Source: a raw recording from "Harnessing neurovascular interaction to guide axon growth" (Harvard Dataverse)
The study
The authors grow microvessels from human brain endothelial cells (hCMEC/D3, unlabelled) and GFP-labelled human brain vascular pericytes in collagen/hyaluronan gels in microfluidic devices. This recording is from the barrier assay; no neurons or axons are described in it.

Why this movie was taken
It is one of several stage positions recorded to measure vessel permeability. 4-kDa FITC-dextran is perfused through the gel, outside the vessels, here with 10 U/mL thrombin, the treatment intended to disrupt the barrier. The file name gives low-hyaluronan gel, grown without flow, day 5, pump 1 µL/min; cells and dye are inferred from the paper. A single confocal plane is shown in grey: GFP (bright cells) and dextran (diffuse) share the 488 nm channel, and dye-excluding cells or lumens look dark. There are 61 frames, 60 s apart, 0 to 60 min, at 0.82 µm/pixel (field about 630 µm). Perfusion onset is unrecorded. Contrast is fixed (gamma 0.7), and brightness is not comparable between movies. Frames are not registered, so gel or focus drift can shift cells or take them out of the plane. The field need not contain a lumen.

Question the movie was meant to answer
How does fluorescence inside any vessel lumens compare with that in the surrounding gel over time when thrombin is present?

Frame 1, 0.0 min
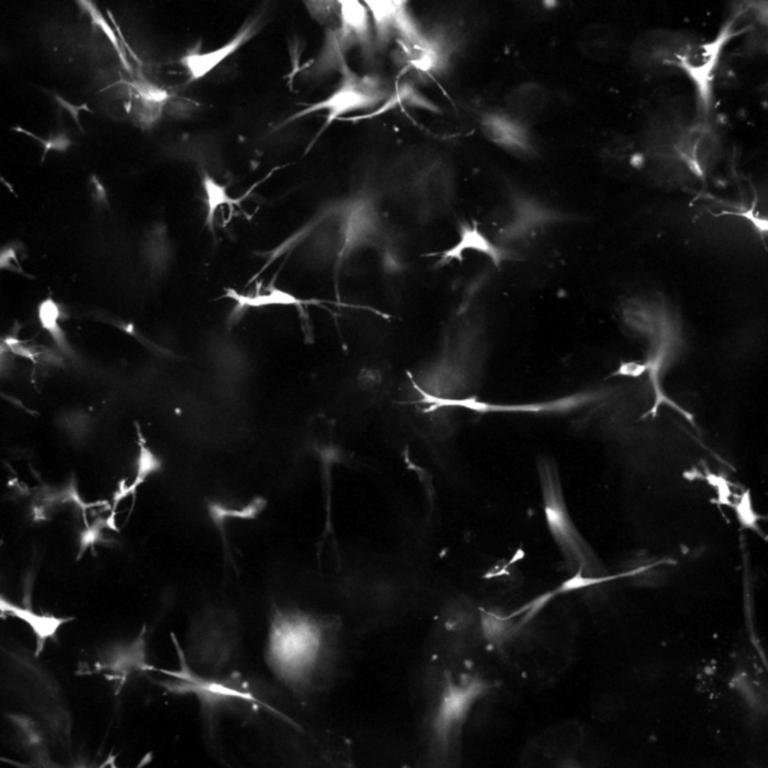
The pericytes at this position are spread and branched inside the collagen/hyaluronan gel, and little or no dextran seems to have reached them yet. Their GFP fills stellate or spindle-shaped bodies with long, forked processes, while the gel between them is almost black; the soft glows are probably pericytes above or below the plane.

In this culture, unlabelled brain endothelial cells form tubes whose adherens and tight junctions limit passage between cells. Pericytes normally lie along such tubes and help stabilise those junctions. Many here instead look like single cells reaching through matrix, though some long or curved processes could be following vessels we cannot see.

The experiment tests the barrier from outside in. In other endothelia, thrombin cleaves PAR1, raising calcium and activating RhoA, so actomyosin contraction pulls junctions apart. Dextran of 4 kDa is small enough to diffuse readily through gel, so an intact lumen should stay darker than its surroundings as dye arrives, and a leaky one should fill. Thrombin might also act on the pericytes directly.

For now the barrier cannot be read: without dye in the gel, a lumen has nothing to be dark against. A few faint rounded outlines near the lower edge could be vessel walls or out-of-focus cells.

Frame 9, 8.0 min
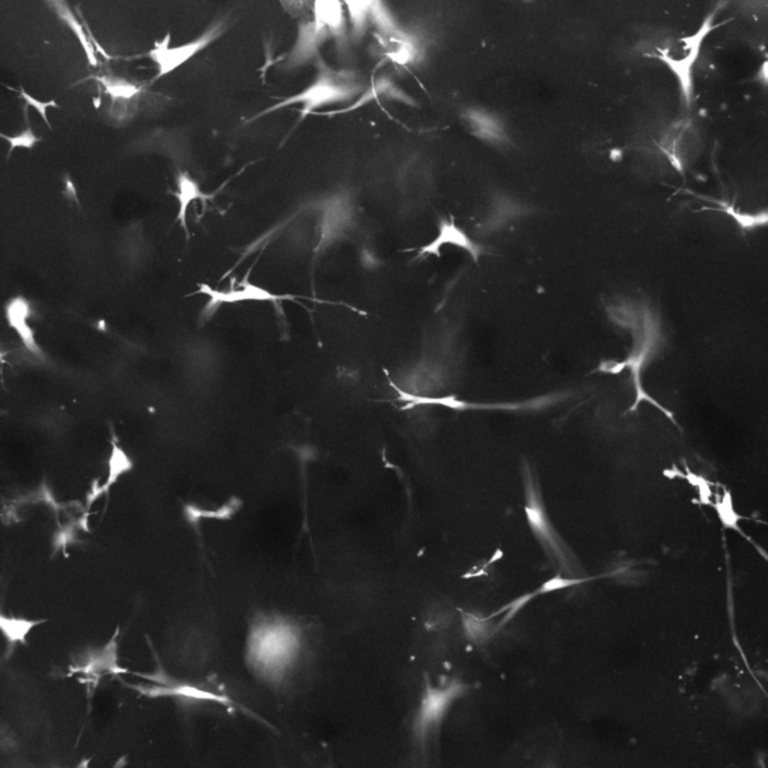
Dextran has begun to reach this part of the gel, so thrombin, delivered in the same perfusate, has probably arrived too. The space between pericytes is almost black for the first two minutes, starts to lift at about 3 min and is clearly grey by 8 min, more so toward the upper left, the side from which dye probably arrives. The rise is broad, without a sharp front, as expected for a small tracer spreading through open, water-filled matrix.

A few weak, soft-edged dark patches now show between cells. They could be unlabelled endothelial cells or lumens excluding dye, but none has a continuous wall, and the rounded outlines noted earlier have become harder to see, so the barrier still cannot be judged.

The pericytes keep their branched shapes, with no clear collective contraction. All shift in the same direction, by about 22 µm at one side of the field and 15 µm at the other, so the gel is moving and slightly deforming, possibly under perfusion pressure; process tips that fade or sharpen are probably crossing the focal plane rather than retracting or growing.

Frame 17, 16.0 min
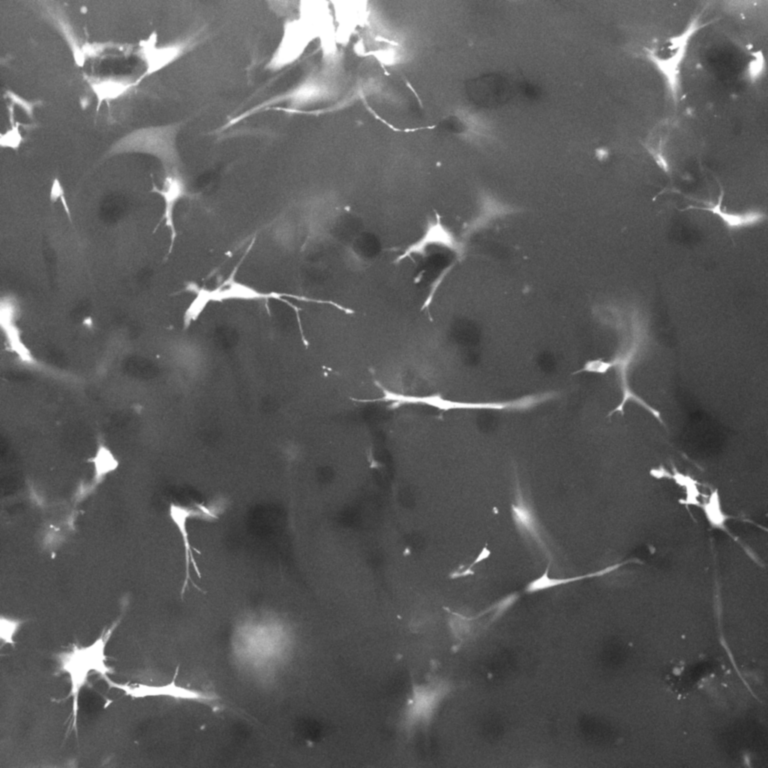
Dextran keeps accumulating in the gel, and anything that excludes it now stands out. The matrix brightens steadily from 8 to 16 min without levelling off, so delivery still outpaces equilibration, and thrombin exposure is presumably rising too.

Many dark patches are compact, rounded and roughly 20 to 30 µm across. That favours unlabelled endothelial cells or small clusters, whose membranes exclude dextran whether or not junctions are tight. A few are elongated, such as the narrow streak below the long central pericyte, and could be cords. The best lumen candidate is the dark oval, about 45 µm long, framed by pericytes near the upper left. It remains darker than the gel at 16 min, but one plane cannot distinguish a sealed lumen from a solid cell cluster.

The pericytes show no collective contraction. The lower-left cell sharpens into a star while processes elsewhere fade, so the gel is probably still moving through the focal plane, which could also bring some dark patches into view.

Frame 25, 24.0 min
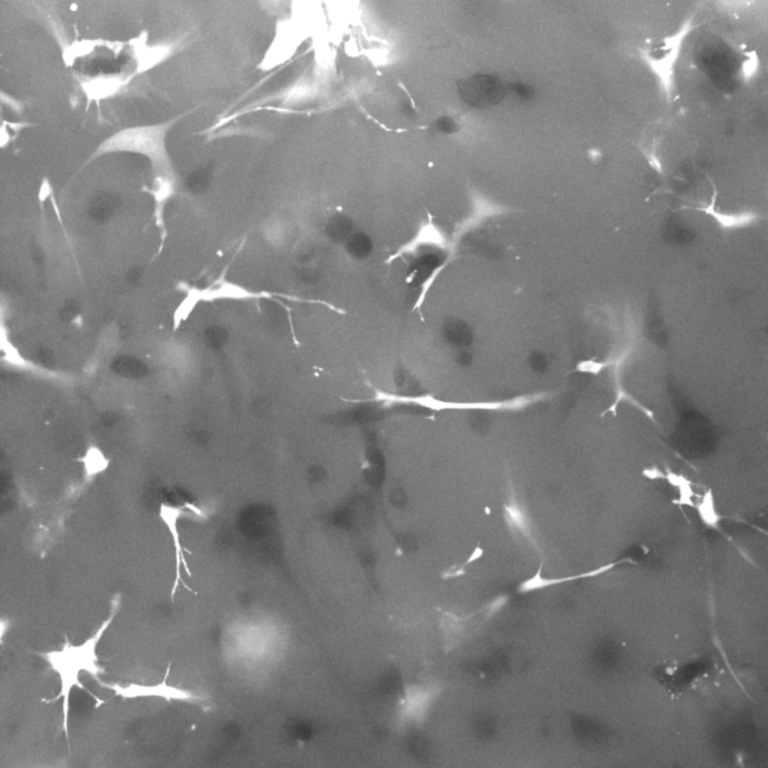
Dextran is still loading the gel, and the excluded shapes now read mainly as whole unlabelled cells, probably endothelial. The matrix brightens at every step from 16 to 24 min and stays somewhat brighter toward the top of the field, so a supply gradient probably persists. Several dark bodies have tapering tails, notably the large one near the right edge and another below centre-left, which suits spread single cells better than cross-cut tubes. Beneath the long central pericyte, a dark band joins the downward streak, making this the most cord-like structure, but it has no wall enclosing a distinct interior.

The dark patches lighten too, including the pericyte-framed oval, yet remain darker than the gel. The two largest bodies hold a nearly constant 55% or so of the brightness around them, as expected if the light comes from dye above and below, so this does not show thrombin-induced leakage.

Pericytes keep their spread shapes while shifting together by about 5 to 8 µm. The small spindle cell at left gains roughly 50 µm of visible process within about 4 min, too fast for growth; it has probably moved into the plane.

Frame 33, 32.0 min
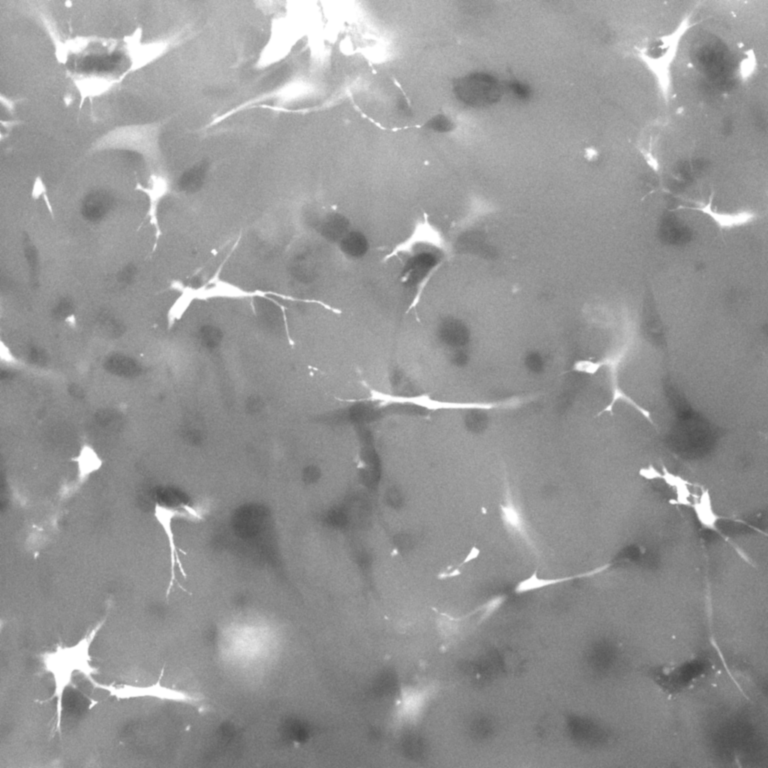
Dextran is still accumulating in the gel through 32 min without a clear plateau, and unlabelled cells continue to exclude it, so half an hour of recording has produced no recognisable barrier failure. The large body near the right edge keeps its tapering extension, and the pericyte-framed oval and the cord-like structure below the long central pericyte stay darker than the gel. None shows dye entering a walled interior. That continued exclusion fits intact cell membranes, but it cannot test whether thrombin has opened junctions.

The small spindle pericyte at left loses about 50 µm of visible process, nearly reversing its earlier gain. Thrombin-driven retraction is possible, but the round dark cell beside it darkens and sharpens while the arched pericyte nearby fades to about half its peak excess over the gel, so axial gel or focus drift is more likely. Pericytes on the left shift 3 to 5 µm and those on the right about 2.5 µm, suggesting slight gel deformation. Most remain spread, with no collective contraction.

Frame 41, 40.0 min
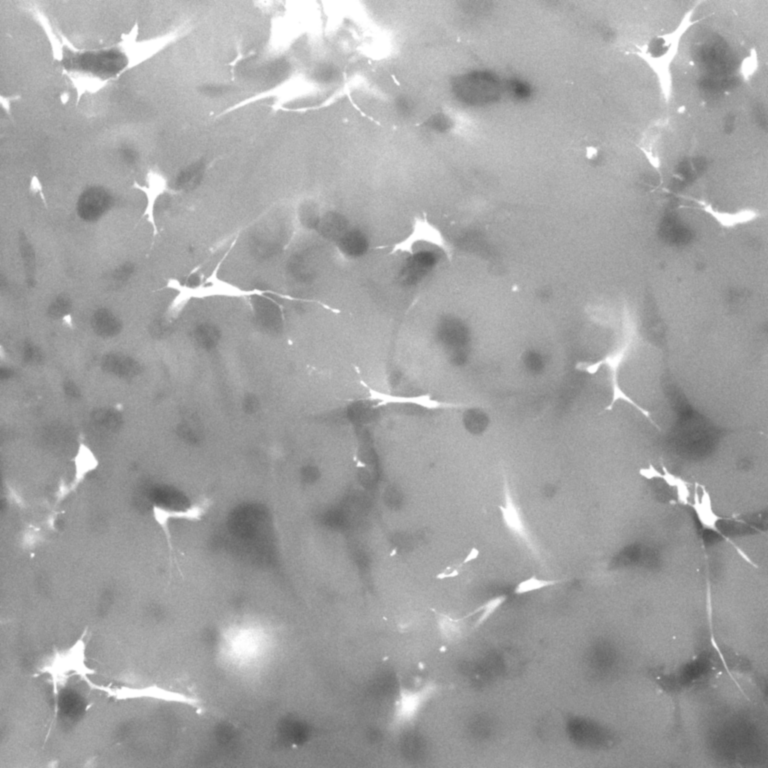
Dextran loading is slowing but has not stopped: the matrix brightens by only about a tenth from 32 to 39 min, against about a quarter over the eight minutes before. Unlabelled cells still exclude dye, and the pericyte-framed oval stays dark with a sharper edge.

Several pericytes lose visible process. The arched cell fades gradually, the long central pericyte loses its far end, and the cell above it loses its descending branch. Thrombin-driven retraction could do this, but a fine GFP process appears around the neighbouring dark cluster, and several dye-excluding cells sharpen, one where the arch was. Axial gel or focus drift explains these gains and losses together.

A thin, curved dark line from the dark body above the long central pericyte down toward that pericyte becomes clearer. With the dark band below and fainter edges above and to the right, it outlines most of a rounded space about 150 by 120 µm, with dark cells inside. This could be a wide lumen with a slender endothelial wall, or matrix bordered by cell processes. Its interior is slightly brighter than the gel outside and has filled at the same pace, so it holds back no dextran; without a delayed entry, that cannot be blamed on thrombin.

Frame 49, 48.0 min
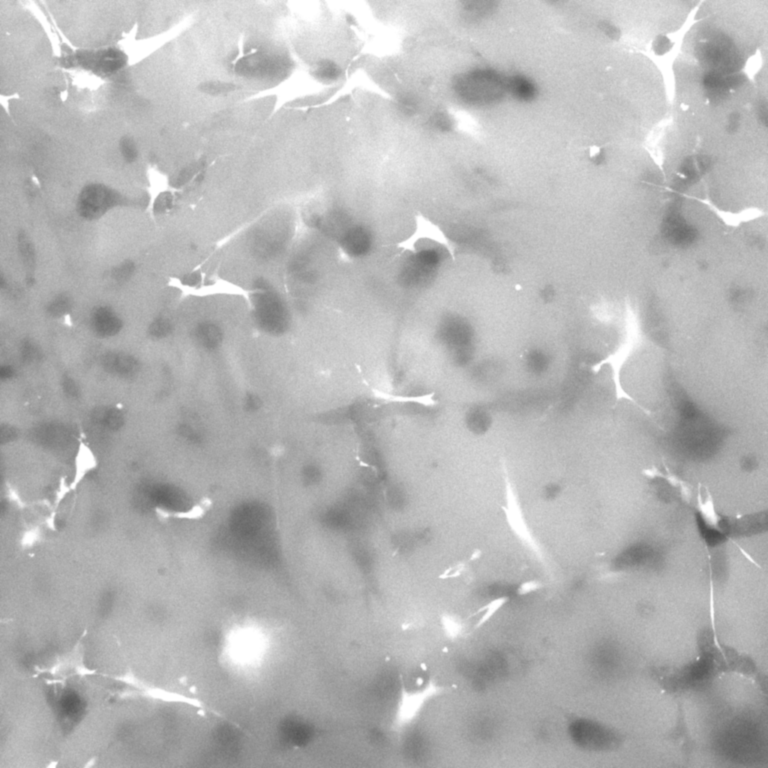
Dextran delivery picks up just after 40 min: the gel's rate of brightening roughly doubles for about four minutes, then eases through 48 min. Other thrombin positions in this series speed up at the same minute, so a change in the shared supply is more likely than a local leak. Unlabelled cells and the pericyte-framed oval stay darker than the gel.

A broad dark band, perhaps 15 to 20 µm wide, becomes clearer between the long central pericyte and the branched pericyte to its right, and continues faintly beneath the former. It is probably an endothelial cord or a grazing cut through a vessel. Near the right edge, a straight-sided dark segment meeting a pericyte is now the best tube candidate. Its interior stays at about 70% of gel brightness, but without a resolved wall it could be a solid process, so thrombin-induced leakage remains untested.

The arched pericyte at upper left has gone, but another pericyte, arching over the dark cluster near the upper centre, regains a process it showed in the first minutes, and the lower-left star returns to about its form at 8 min. Sideways gel motion has also reversed, by about 2 to 3 µm. This return toward earlier views strongly favours axial drift; local thrombin-driven retraction cannot be excluded, but the pericytes do not contract together.

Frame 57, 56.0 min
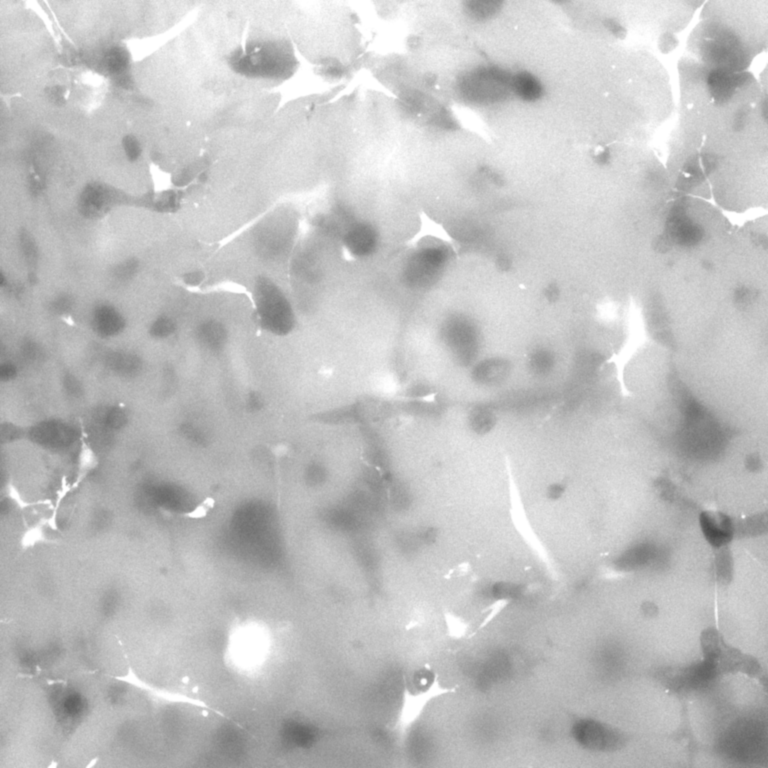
Dextran is still accumulating in the gel at 56 min, and unlabelled cells go on excluding it, so their membranes still look largely intact after nearly an hour of recording. The pericyte-framed oval loses its frame and gives way to a rounded dark body with tapering extensions. It is therefore more likely an unlabelled cell wrapped by pericyte processes than a lumen.

Near the right edge, the pericyte body loses most of its remaining GFP signal within about 5 min, while the dark body beneath it sharpens and a downward arm, faint before, becomes distinct beside the straight-sided one. This branched shape could be a vessel junction or an endothelial cell extending two processes. The probable endothelial cord near the centre stays continuous, with no resolved lumen.

Between that cord and the dark cells above it, an oval about 30 µm long gradually sharpens into a dark rim around a paler centre. It could be a small dye-containing lumen, but rim and centre emerge together, so this is not seen filling; a cell cut through a vacuole would look similar.

The central spindle pericyte sharpens and others reveal fine branches as neighbours fade, again favouring axial drift over a collective thrombin contraction.

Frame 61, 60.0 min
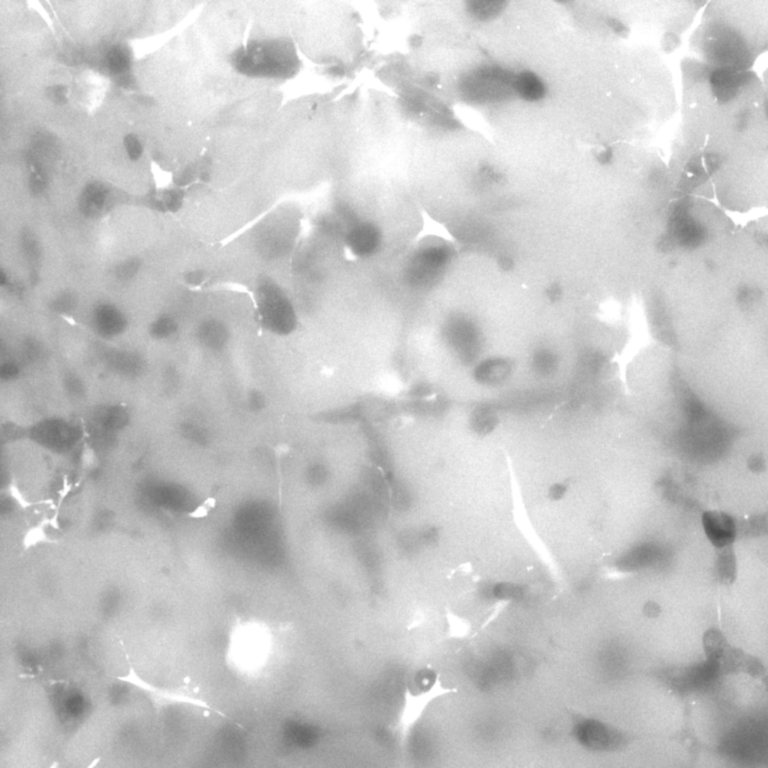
Dextran keeps entering the gel to the end: brightness rises by about 4% in these last four minutes, nearly the same rate as over the eight before, and the unlabelled cells stay darker. The gel has not equilibrated with its supply within the hour.

At the branch point near the right edge, the central body remains the darkest and the downward arm gains a crisper, blunt end. A fainter third extension reaches up and to the left, and a fine GFP process, now fading, runs from below the arm toward another dark cell. Probably one or more endothelial cells meet here alongside a pericyte process; a three-way vessel junction remains possible, but no wall or lumen is resolved.

The small oval's rim sharpens while its centre stays slightly below gel brightness, without progressive filling, so a vacuole or a lumen that already held dye both remain possible. The last fragments of the lower-left star fade above a sharp dark cell, while the fine process left of centre stays visible, having been present at the start and lost at mid-recording. This again fits axial drift.

The hour ends with no collective pericyte contraction and no lumen seen filling, so this field leaves thrombin's effect on the barrier undetermined.

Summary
Endothelial junctions should keep a lumen darker than the surrounding gel, and pericytes normally support those junctions. In other endothelia, thrombin opens them through calcium and RhoA-driven contraction; in umbilical vein monolayers, permeability peaks within 10 min and recovers by about 60 min (PMC4254100). At 0 min, GFP-labelled pericytes lie spread in nearly dye-free matrix. Dextran begins to arrive at about 3 min, presumably with thrombin, from the upper left. Loading is fastest near 16 min, slows to about a third of that by 39 min, picks up just after 40 min as at other positions in the series, and is still under way at 60 min.

The dye exposes many unlabelled cells, probably endothelial, as dark bodies. Most are compact or tapering; a few form cord-like structures near the centre and a branched structure near the right edge. The two largest bodies keep 50 to 60% of local gel brightness from 8 to 60 min, probably out-of-focus dye light. Pericytes gain and lose visible processes, and several views from the first minutes, especially on the left, return after 40 min as the gel's sideways motion reverses. Axial gel or focus drift therefore explains most changes. The pericytes show no collective contraction.

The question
This movie does not answer the question, because no lumen with a complete, identified wall can be compared with the gel. The gel fills between 0 and 60 min, and the frames at 16, 32, 48 and 60 min show dark bodies remaining below its brightness. That fits intact cell membranes but cannot report junctional permeability. The pericyte-framed oval looks like a solid, tailed cell by 56 min, and the cords could be solid too. The nearest thing to a large lumen is the rounded space above the long central pericyte, about 150 by 120 µm and best outlined at 36 to 43 min. Its interior reaches half its 40-min brightness within about 1 min of the adjoining gel and is slightly brighter than it at 40 min. It may be a lumen that never excluded dextran, or simply matrix between cells. The small oval with a pale centre, clearest at 60 min, came into focus with rim and centre together, so it was not seen filling. Neither leakage nor protection is shown; drift, unknown perfusion onset and the lack of a matched untreated field limit the reading further.

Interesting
1. A dark rim encloses a paler centre in the small oval near the central cord (56 and 60 min). It could be a vacuole or early lumen, since endothelial vacuoles contribute to lumen formation in other 3D systems (PMC7307772). A rounded body touching a lower pericyte differs: it holds a compact spot much brighter than the gel, more like GFP-bearing debris. Confidence is low. Z-stacks with membrane and junction labels, plus dye added after lumen identification, would test this.

2. Several pericytes touch or partly frame dye-excluding cells, notably near the upper left and upper centre, suggesting pericyte–endothelial contact without a recognisable vessel. This matters because thrombin-exposed brain pericytes can loosen brain endothelial junctions over 24 h in co-culture (PMC5425209). The close apposition is fairly clear; the partner's identity is not, as it could be a pericyte lacking GFP. CD31, PDGFRβ and basement-membrane staining would distinguish these.

3. Many dark cells remain compact and separate, so endothelial assembly at this position may be poor, perhaps because of low hyaluronan or no flow. A static high-hyaluronan field without thrombin also shows scattered dark cells, so thrombin is not needed for the pattern. Confidence is moderate for the pattern and low for the cause; one plane may miss tubes. Volume imaging before thrombin, across gel and flow conditions, would test it.

